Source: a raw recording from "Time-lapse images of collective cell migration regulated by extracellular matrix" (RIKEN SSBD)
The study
The authors seeded human bronchial epithelial (NHBE) or MDCK cells sparsely or as stencil-shaped patches, and tested how extracellular matrix (a printed fibronectin zone, a Matrigel cover, or locally carved Matrigel) affects their movement as a group.

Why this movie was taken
It is one fibronectin-patterned recording in a collection that also has unpatterned controls. Primary NHBE cells were seeded as a patch (triangular at seeding, per the archive) through a PDMS stencil, since removed. The stencil, soaked in 50 µg/ml fibronectin, printed a coated zone around the uncoated seeding area; the dish beyond is uncoated. Fibronectin is not visible and the zone's outer boundary is not recorded. No gel cover is described. Greyscale phase contrast, no fluorescent marker, 4x objective, 5.66 µm per pixel (field 6160 x 6522 µm), 198 frames 5 min apart, 0 to 16 h 25 min. Time 0 is the start of recording; the delay after seeding is unknown. No stimulus during recording is documented. Six tiles were stitched and blended, so broad shading is optical. The fixed dark band and bright material at left are probably on the dish, not cells (inferred).

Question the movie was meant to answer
On a dish with a fibronectin-coated zone around the seeding area, do the patch's position, outline and area change over time, and if so how?

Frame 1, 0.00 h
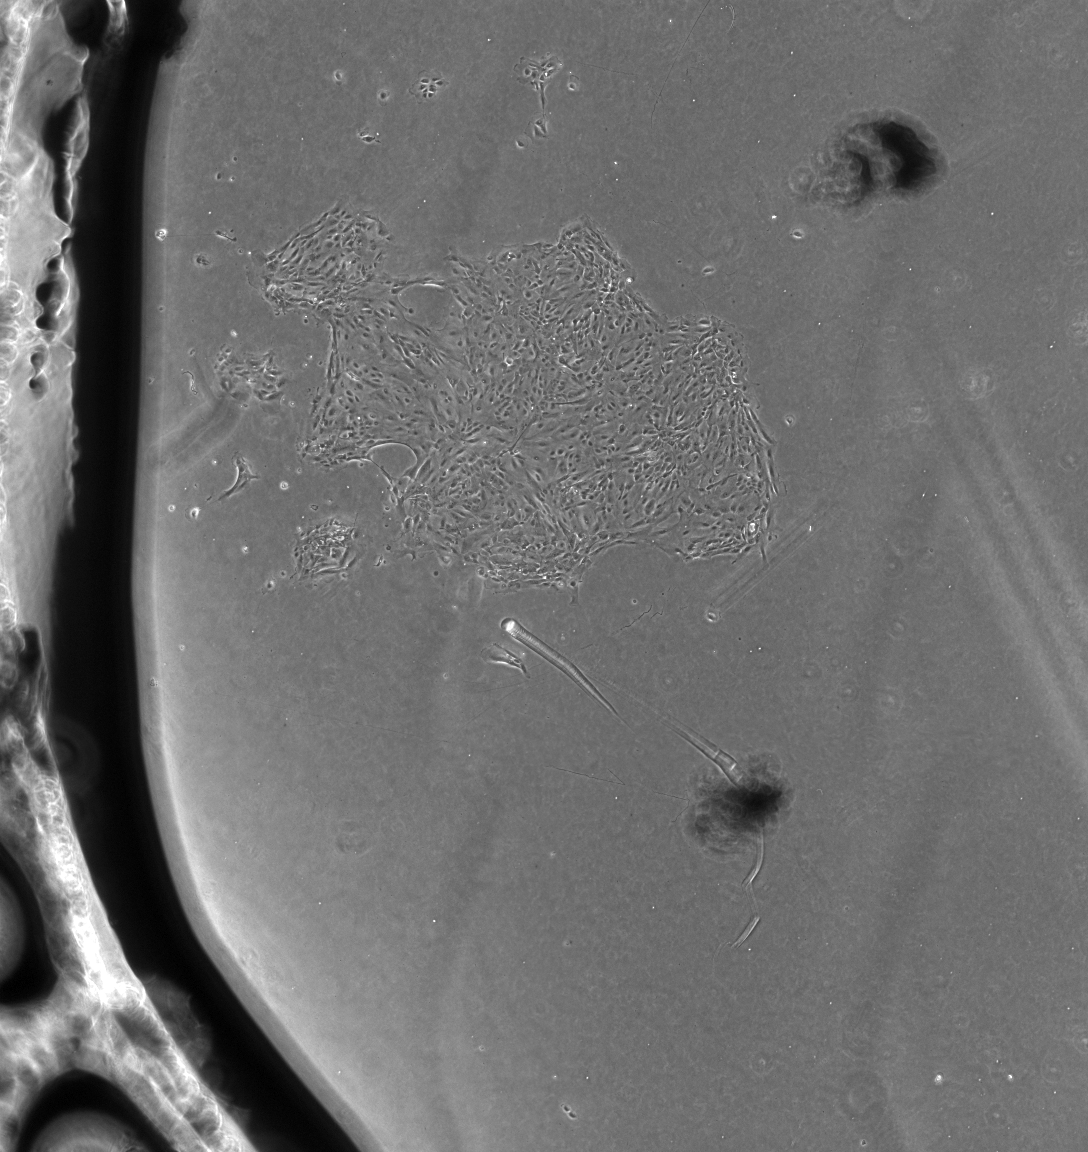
The system is a patch of primary human bronchial epithelial cells, the basal-type cells that resurface the airway after injury. Each cell grips the substrate through integrins and pulls with actomyosin, while cadherin junctions pass that force to neighbours, so a sheet can move as one body. Fibronectin, a ligand for integrins such as α5β1, typically strengthens adhesion and helps edge cells extend lamellipodia. Here it was printed around an uncoated seeding area, so the experiment asks whether edge cells that find this zone pull the patch outward, shift it as a whole, or merely reshape it.

At the start of recording the cells are already attached, spread and joined into a largely continuous monolayer roughly 3 mm across, covering about 4.2 mm². Its outline is lobed rather than triangular, so the cells have probably already moved, or the patch filled unevenly. Many cells are elongated, with neighbours sharing an orientation in local streams, which suggests coordinated polarity, though one frame cannot show movement. Cells line smooth concave bays between lobes. Where one corner lobe meets the main sheet, a thin bridge of long cells roofs a rounded cell-free gap about 0.3 mm wide, while the lobe and sheet are broadly joined below it. Smooth bays and the stretched bridge both suggest edge tension, perhaps from actomyosin. Small islands and single cells lie outside the sheet, possibly strays from seeding or detached migrants. Which edges already touch fibronectin cannot be seen.

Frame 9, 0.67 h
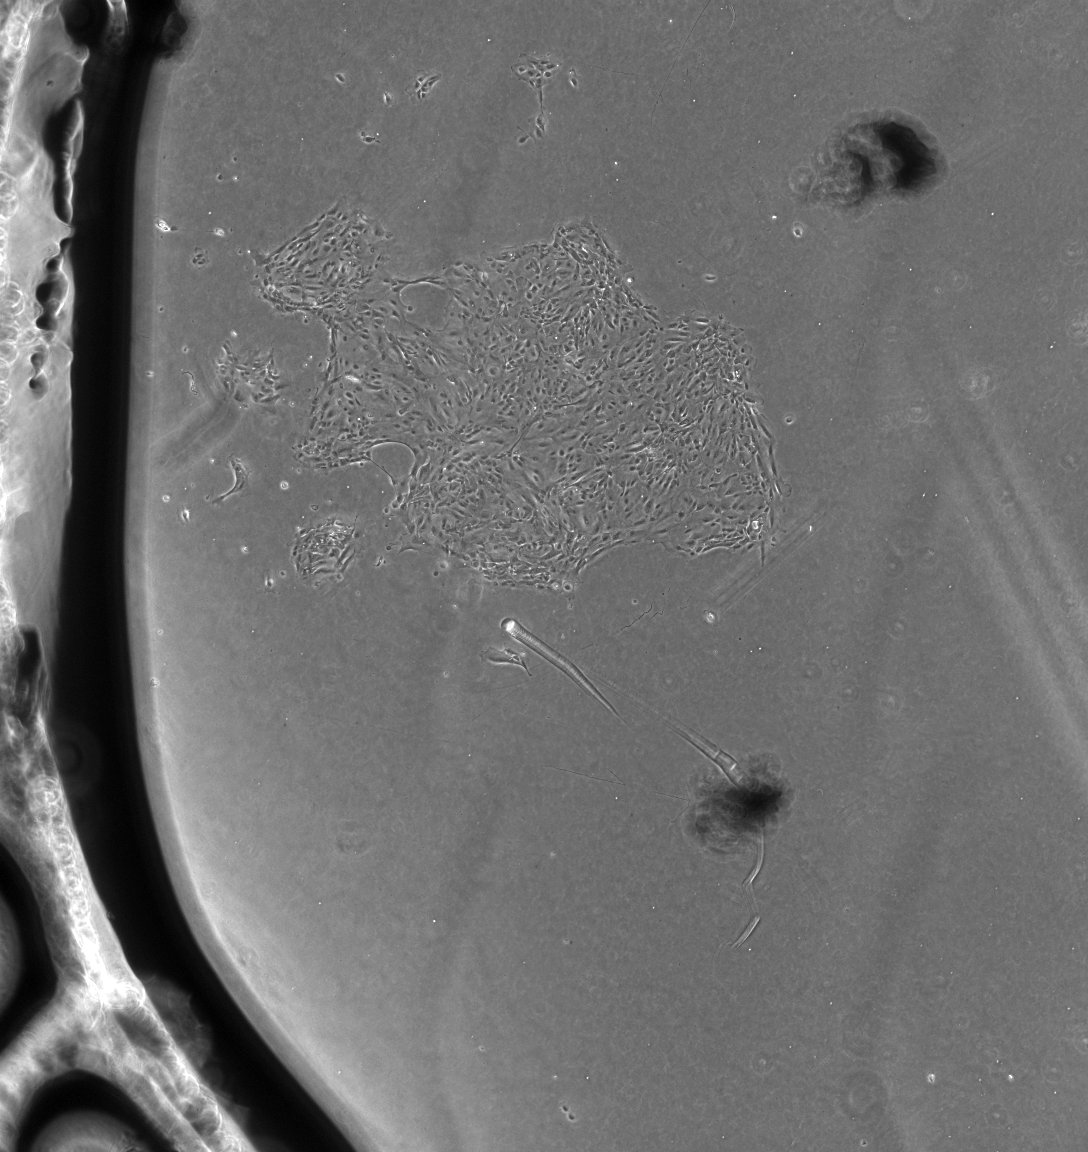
The patch stays anchored as a whole while its cells remodel locally, as expected if edge cells move faster than the bulk they are tied to. Over 40 minutes the main sheet keeps its place, lobes and concave bays, and its area changes by less than 1%. The corner lobe beyond the thin bridge barely moves, by a cell width at most. The shoulder on the opposite side bulges outward by about 40 µm, while the lower margin beneath it draws in by a similar amount. Protrusion at one place and retraction close by suggest edge cells redistributing, more than spreading or a shift of the whole patch.

Cells outside the sheet change most clearly. The branched cell or small group near the detached islands becomes a curved, less branched form, and the cells below the patch also draw in and re-spread. That probably reflects lamellipodia extending and retracting through actin turnover, with no sheet-wide junctions to restrain them. The smooth bays and bridge persist, consistent with continuing edge tension. Nothing here yet isolates a fibronectin effect.

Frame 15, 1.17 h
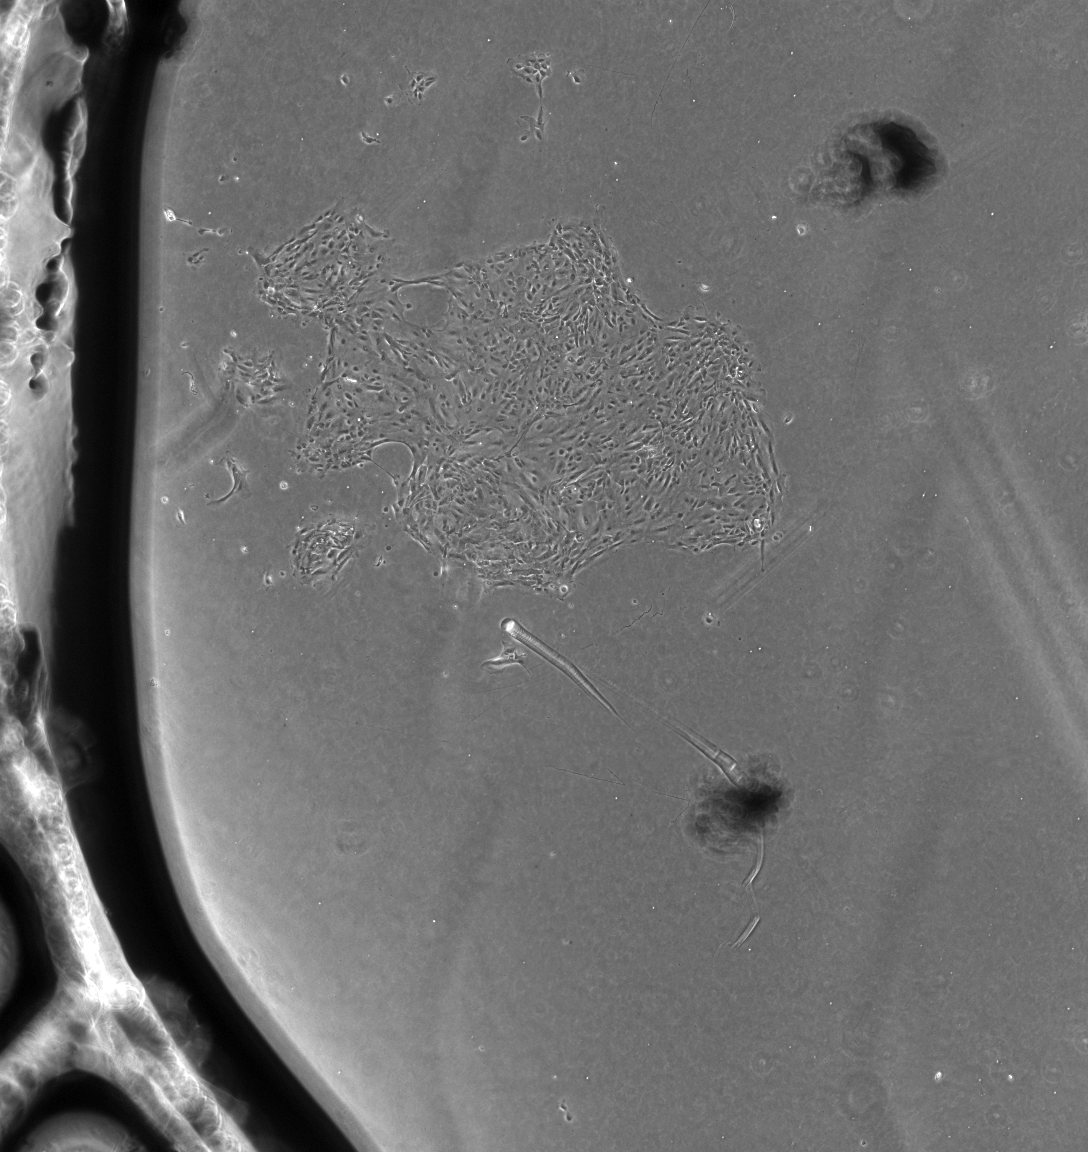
The patch still holds its ground while its cells reorganise under tension. Over this half hour the sheet shows no net shift and its area rises by less than 1%, with outer lobes advancing by no more than about a cell width. At the bridge, the long cells stay stretched across the rounded cell-free gap, whose smooth arched roof persists, while cells at the gap's sides begin to creep in. Probably tension along the bridging cells keeps the roof smooth as protrusions work at the flanks, although the adhesions that hold it cannot be seen. The smooth bay on the lower flank persists.

Outside the sheet, in the small group beyond the upper edge, the tail of the compact upper cluster and the tip of the lower cells draw apart until only a fine thread joins them, as if both sides pulled on one contact. Near the corner lobe, two strays extend long processes toward each other without clearly joining. The curved stray near the islands becomes a slimmer crescent with little net travel. Protrusion is active but not yet converted into outward spread, so a fibronectin effect remains unproven.

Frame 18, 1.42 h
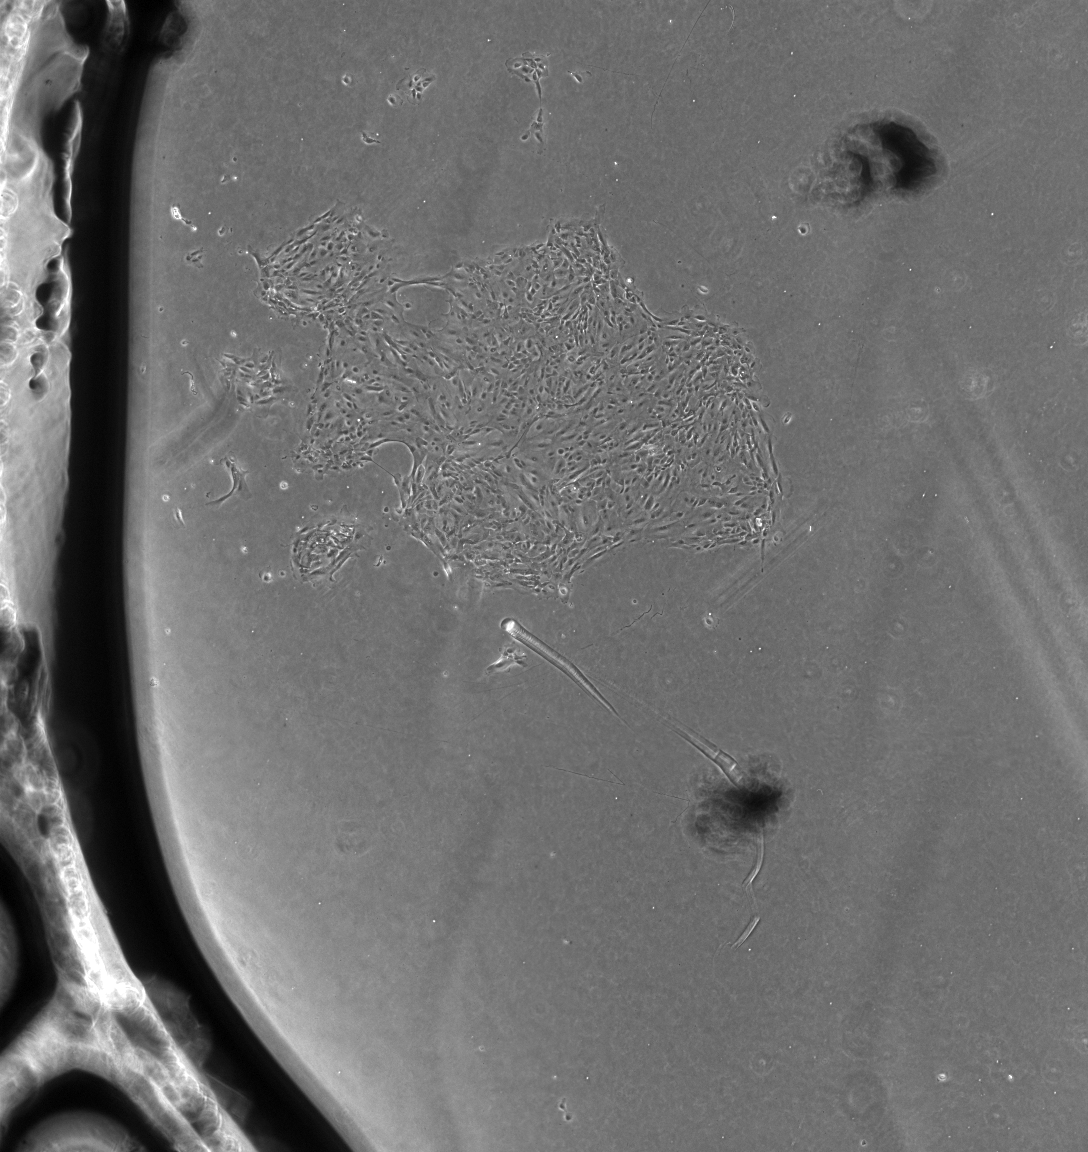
The cells outside the sheet keep remodelling their contacts, while the cohesive patch stays where it is. Near the corner lobe, one of the two strays reaching toward each other loses its long process: at 1.25 h it is still stretched out from the cell body, and by 1.33 h only a detached-looking bead remains where its tip was. By 1.42 h the bead lies against the other stray's process. That speed fits a stretched process breaking or recoiling under actomyosin tension, more than cells walking apart.

In the small group beyond the upper edge, a lower cell withdraws a broad sideways protrusion between 1.33 and 1.42 h, so the lower cells look more compact. The fine thread joining them to the upper cluster is still there, so that contact is stretched but not lost.

The strays below the patch shift shape, with little net travel. The main sheet's lobes, taut bridge and smooth lower bay persist without a clear change in area, so its junctions and adhesions appear to balance their load. No fibronectin-directed spread is evident.

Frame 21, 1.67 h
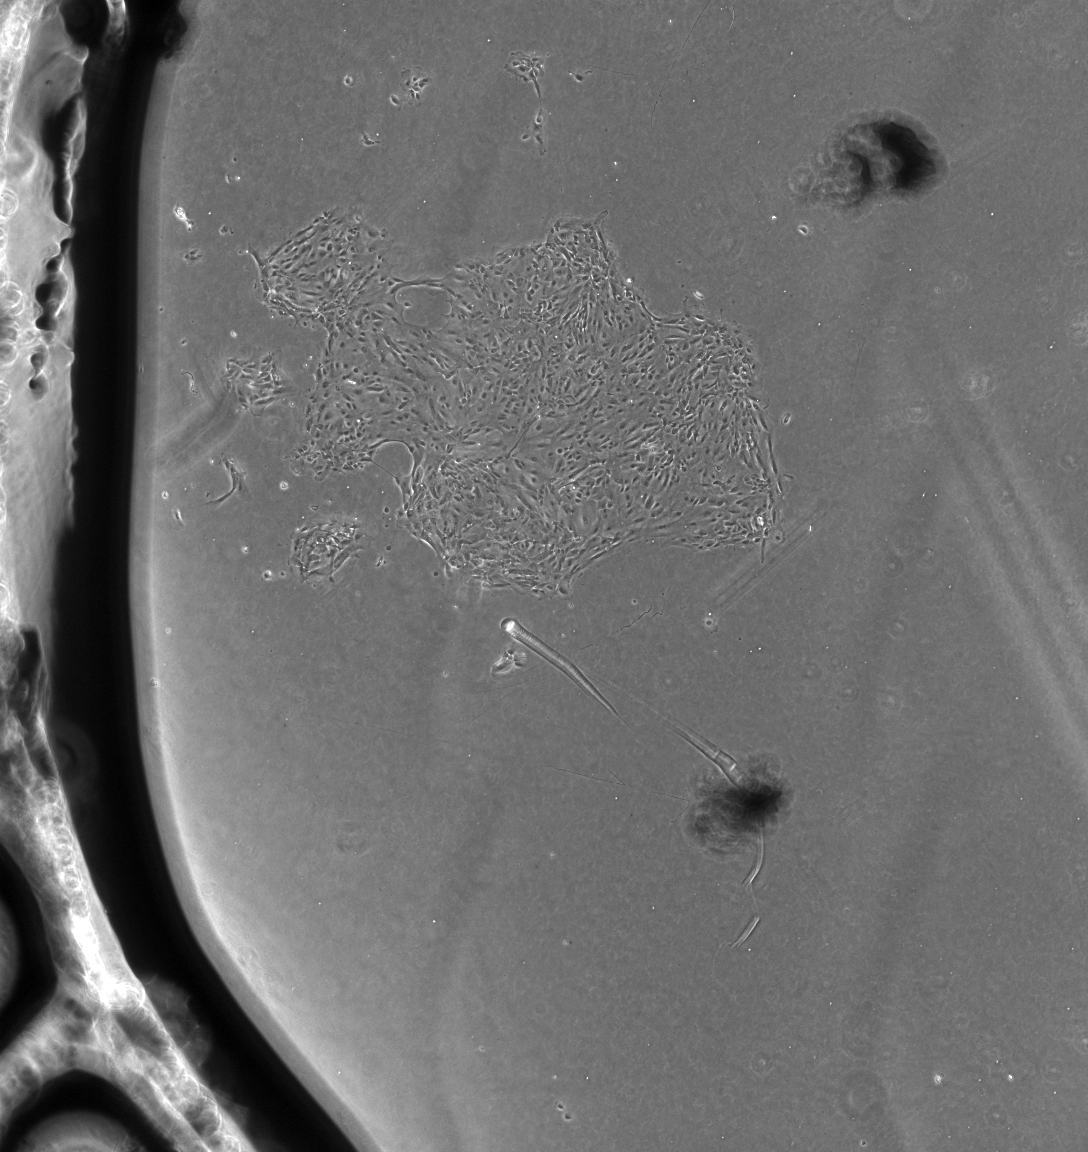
The patch remains in mechanical balance over these 15 minutes: its lobes, taut bridge and smooth lower bay keep their positions, with no clear change in area. The dark band at the dish edge shifts slightly while the cells do not follow, so it is no sign of patch migration.

The clearest activity is still among cells free of the sheet. The strays below the patch draw in their spread, pronged processes and become more compact, with rounder, brighter bodies by 1.67 h. Phase contrast brightens thicker cells, so they have probably loosened adhesions and contracted through actomyosin. Temporary retraction before re-spreading, rounding for division or early detachment would look alike so far. In the small group beyond the upper edge, the upper cluster's tail cell stays stretched toward the lower cells and a fine thread still spans the gap, while the nearest lower cell rounds and brightens. The pull across that contact therefore continues without reconnection or clear rupture. The crescent-shaped stray barely moves. Loose cells thus keep cycling their protrusions without gaining ground, and no fibronectin-directed spread is evident.

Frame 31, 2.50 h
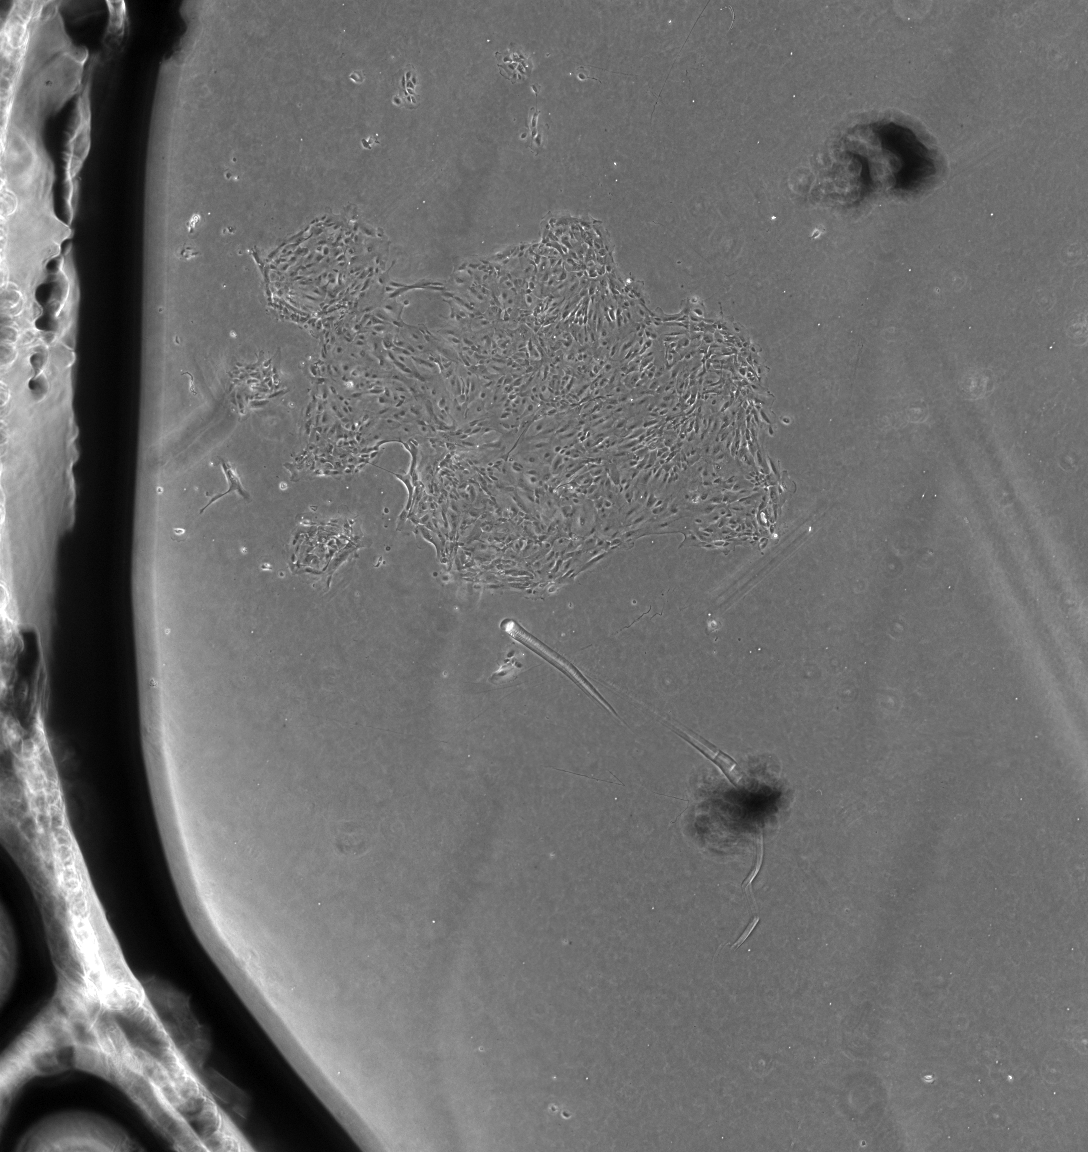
The patch still keeps its place and overall area, but its margin is being reworked locally. Its lower corner beside the smooth bay draws out into a more pointed tip, and the shoulder on the opposite flank edges outward by about a cell width. Below that shoulder, the straight row of long cells along the margin becomes more ragged. Probably some edge cells are swapping tension along the margin for protrusion outward, though turning within the row would look similar. The bay and taut bridge persist, so tension and spreading coexist.

The strays below the patch remain attached and elongate along a shared axis, which favours temporary retraction over detachment or division rounding. The crescent-shaped stray branches again, with little travel. Beyond the upper edge, the cluster's stretched tail cell lets go of the cluster between about 2.3 and 2.5 h. It shortens into a small separate body still tethered by the fine thread to the lower cells, so the contact failed on the cluster's side. Opposite edges advance slightly, which looks more like local spreading than patch migration; fibronectin's role remains unresolved.

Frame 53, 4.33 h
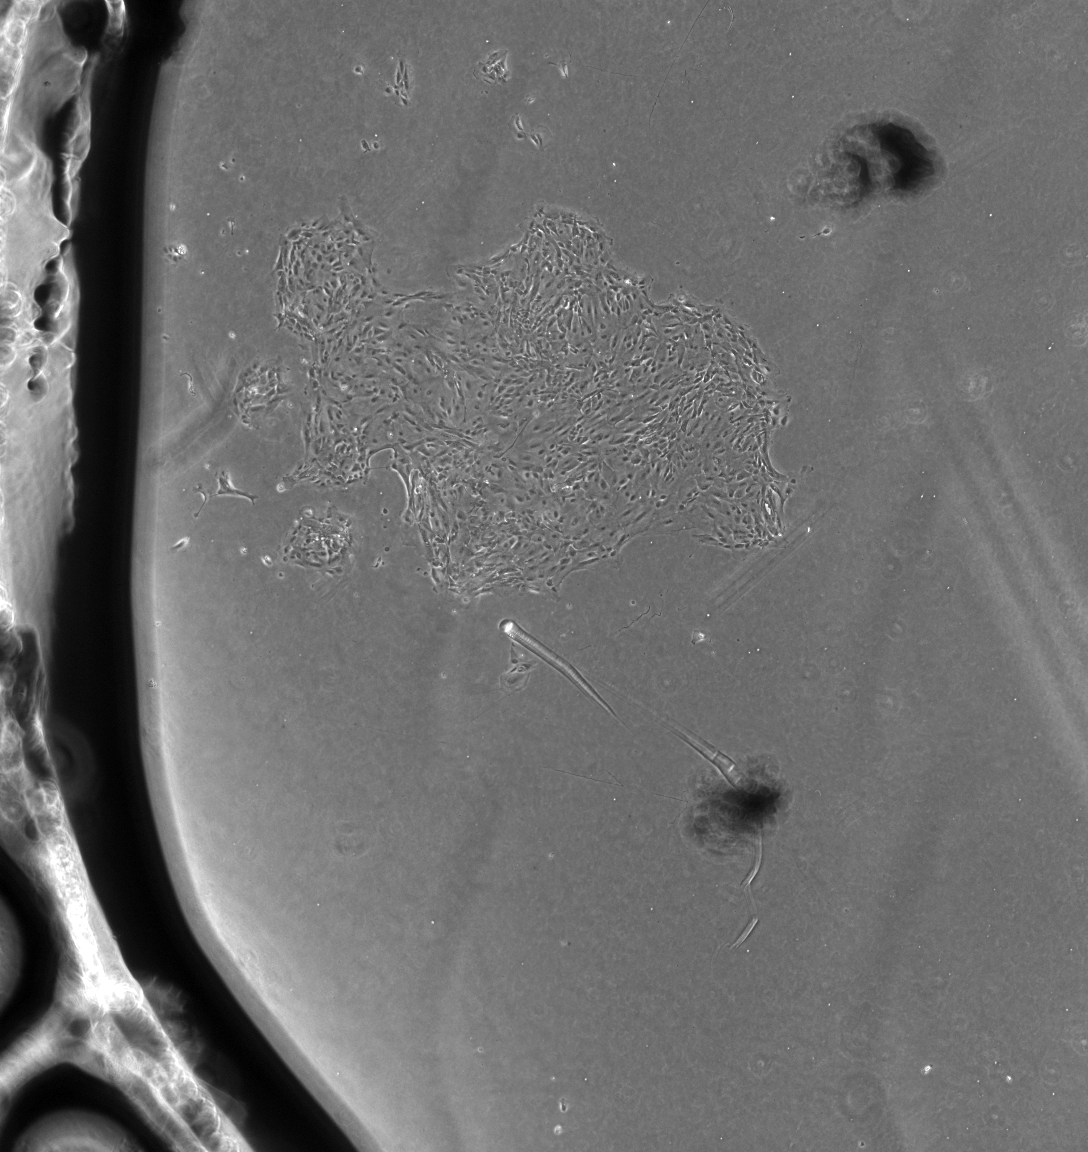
The patch is now exchanging ground along its margin, with some edge cells protruding while others let go. The corner lobe loses its outward-pointing tip between about 3.1 and 3.4 h and is rounder and narrower by 4.33 h, having given up roughly 150 µm. That outward reach was not a lasting advance. Its leading cells probably released weak adhesions and were pulled back by actomyosin tension through the lobe.

Meanwhile the upper lobe edges outward, and the opposite flank advances by a few cell widths at two horns with a smooth new bay between them. This suggests better-gripping cells pulling forward while contractile cells hold taut between them. The older lower bay narrows as its edges close in. Gains and losses roughly balance, so the outline changes more than area or position.

The cluster beyond the upper edge travels roughly 100 µm sideways, so loose cells can now migrate, not just cycle protrusions. Uneven advance might reflect patchy fibronectin contact, but local cell density or polarity could do the same.

